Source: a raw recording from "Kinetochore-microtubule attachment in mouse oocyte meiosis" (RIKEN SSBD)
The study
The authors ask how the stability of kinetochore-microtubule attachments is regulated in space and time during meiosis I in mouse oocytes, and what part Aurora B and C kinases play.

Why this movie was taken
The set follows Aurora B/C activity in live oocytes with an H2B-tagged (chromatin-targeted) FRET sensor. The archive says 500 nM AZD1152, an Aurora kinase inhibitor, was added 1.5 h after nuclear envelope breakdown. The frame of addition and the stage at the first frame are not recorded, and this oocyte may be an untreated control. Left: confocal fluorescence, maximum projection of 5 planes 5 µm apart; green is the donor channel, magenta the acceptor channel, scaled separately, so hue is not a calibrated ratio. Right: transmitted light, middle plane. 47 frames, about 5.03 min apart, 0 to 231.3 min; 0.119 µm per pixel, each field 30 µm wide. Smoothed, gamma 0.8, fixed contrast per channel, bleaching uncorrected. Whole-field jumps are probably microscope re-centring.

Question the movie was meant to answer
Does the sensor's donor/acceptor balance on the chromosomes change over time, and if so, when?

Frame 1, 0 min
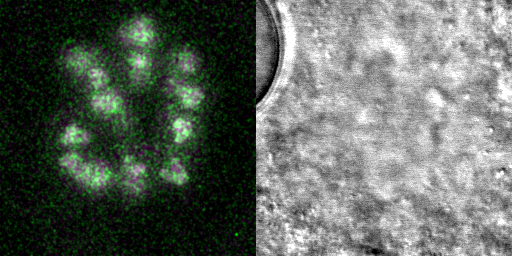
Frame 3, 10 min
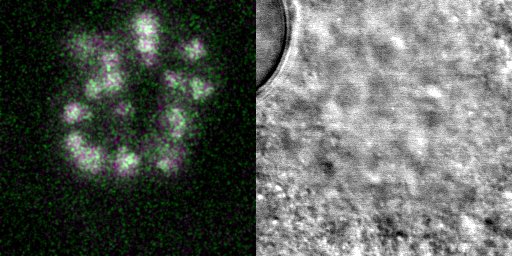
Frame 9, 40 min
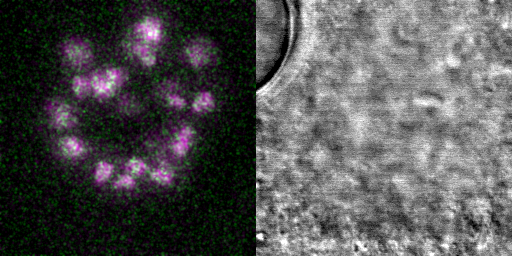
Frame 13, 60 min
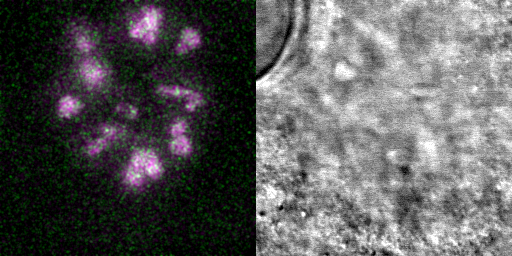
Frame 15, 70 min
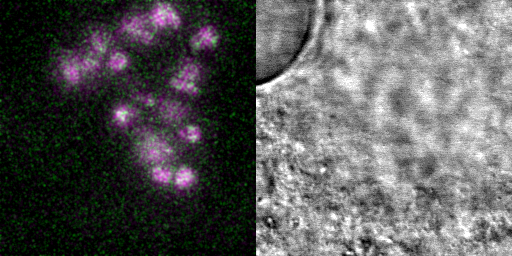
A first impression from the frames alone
Chromatin-wide sensor switch starts at or before the first frame and takes tens of minutes. Seen: on every body donor falls (about 35% by the earlier measurement) while acceptor rises (about 25%). The displayed balance drops from 1.39 to about 0.7 by 45 min, halfway near 14 min, then stays flat to frame 47. Known: in this sensor design a lower donor/acceptor balance means net dephosphorylation. Inference: Aurora B/C inhibition began near the start. The smooth decay may give the combined rate of drug entry and phosphatase activity on meiotic chromatin, which is rarely measured in one live oocyte. The lack of recovery over about 3 h shows no adaptation of the kinase-phosphatase balance.

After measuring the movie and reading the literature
Kinase sensor switches off across chromosomes within 45 minutes
In this mouse egg cell, and in one of three others checked, a fluorescent sensor of Aurora kinase activity on the chromosomes went from a high to a low reading in about 40 to 45 minutes and stayed low, most simply because an Aurora-blocking drug was added near the start of filming, although no addition time is recorded.

The cause is not directly tested: no addition time, treatment label or non-phosphorylatable control is recorded, and I measured display data, not raw counts. The observation itself is real.

In L14 the donor/acceptor balance on the chromosomes falls from 1.37 to 0.68 in 45 min and stays at 0.62-0.70. Summed donor falls 42% while acceptor rises 20%. Opposite movement is what a change in energy transfer gives, and bleaching or defocus does not. Segmented bodies change together at this resolution: their ranges in frames 1, 4 and 12 do not overlap. Some scatter exceeds pixel noise, in L13 especially, but an unchanging movie is as scattered.

The fall occurs in 2 of 4 oocytes. L13 falls on the same frame clock, half way at 18 min against 13.4 min. L3 stays flat and L18 declines only about 9%. Scaling each movie by its background noise, assuming equal detector settings, puts all four on two levels: about 0.52 (L14 and L13 at start, L3 throughout) and about 0.25 (L14 and L13 at end, L18 throughout). A slope measure that ignores offset agrees. The simplest reading is drug near the first frame in L14 and L13, no drug in L3, and an unphosphorylatable or already inhibited sensor in L18. These labels are inferred. L3 starts later in meiosis, so a normal early decline remains possible.

Could the processing make it? Separate projection of noisy planes understates weak donor signals, but in simulation this gives about a 10% drop in ratio against the 50% seen, and dim and bright regions agree. Contrast is fixed within the movie, averaging over bodies is checked by the per-body ranges, and all 47 frames were used.

Two inferences of the first reader fail. The curve is not a phosphatase rate: an exponential from frame 1 fits worse than a 3-min lag plus 14-min decay, and two steps fit as well; drug entry cannot be separated. Nor does the plateau show lack of adaptation. With drug presumed present and the sensor near its low level, a phosphatase change would be hard to see. The plateau is not perfectly flat either: L13 rises 0.018 per h, and window-by-window noise scaling gives late rises in L14, L13 and L3.

As biology this is an expected control. The nearest paper opened, PMC4798973, reports loss of phosphorylation from a chromatin Aurora sensor after inhibitor in HeLa cells. What is left is a time course in meiosis I, in raw data filed under the paper's own Figure S6C. I could not open that paper, so classing it as in the source is inference.

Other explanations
Bleaching: could lower donor, but acceptor rises 20%, the fall stops at 45 min, and L3 and L18, imaged for 47 frames each, do not fall. Under 3%.
Gain, laser or focus change: donor background and its noise are steady in L14; frame 44 defocus or misposition leaves the ratio unchanged. A fall in donor excitation would not raise the acceptor. Under 3%.
Normal early meiotic decline: L3 stays high but starts later, with stretched bivalents, and L18 is low from frame 1, so a stage-matched untreated test is missing. About 6%.
Sensor maturation or expression: would not be expected to give a 40-min fall to a shared floor. About 2%.
Projection bias: each channel is projected separately, and simulation gives weak signals too little (recovery 0.81 at the L14 starting donor signal, 0.73 at its end). That accounts for about 10% of the ratio, against a fall of about 50%.
Single-step dephosphorylation starting at frame 1: disfavoured in L14 (AICc 29 worse) and L13.

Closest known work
PMC4798973 (opened in passages), the nearest: H2B-targeted Aurora B FRET sensor in mitotic HeLa cells; raising ZM447439 causes sensor dephosphorylation, followed live in single cells, with bistability at intermediate dose. Same: sensor type, inhibitor class, direction. Differs: somatic mitosis, other drug. Left as new: only the time course in meiosis I oocytes, and that is probably in the source figure.
PMC7363986 (opened in passages): describes the source study's AZD treatment of oocytes and uses fixed pS55-Hec1 staining; no FRET sensor in the passages returned.
PMC11442388 (opened in passages): 0.5 uM AZD1152-HQPA in live mouse oocytes, meiosis II, scoring misalignment; no activity sensor in the passages.
PMC4685510 (search abstract only): profiles Aurora inhibitors including AZD1152-HQPA.

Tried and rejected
Plain exponential. Asynchronous bivalents: scatter above pixel noise is seen in L13 frames 4-5 (reduced chi2 6.6, 5.6) and L14 frame 5 (4.3), but L3, which does not change, reaches 9.1; small delays between bodies are not excluded, and bodies were not tracked. Spatial gradient, size dependence, centre-to-edge difference: none consistent. Different onset in L13 and L14: half times differ (18.0 v 13.4 min), but the L13 lag depends on the fit (11.2 min in a check, 4.9), so not claimed. Unscaled comparison between movies: display is scaled separately; replaced by noise scaling, which is approximate. L18 is least secure because its donor is weak (1.6 noise units), where simulated projection recovery is only about 0.6; yet its dim and bright regions agree within about 0.03. Single-frame faults not counted: L18 frames 20 and 26, L3 frame 13, L14 frame 44.

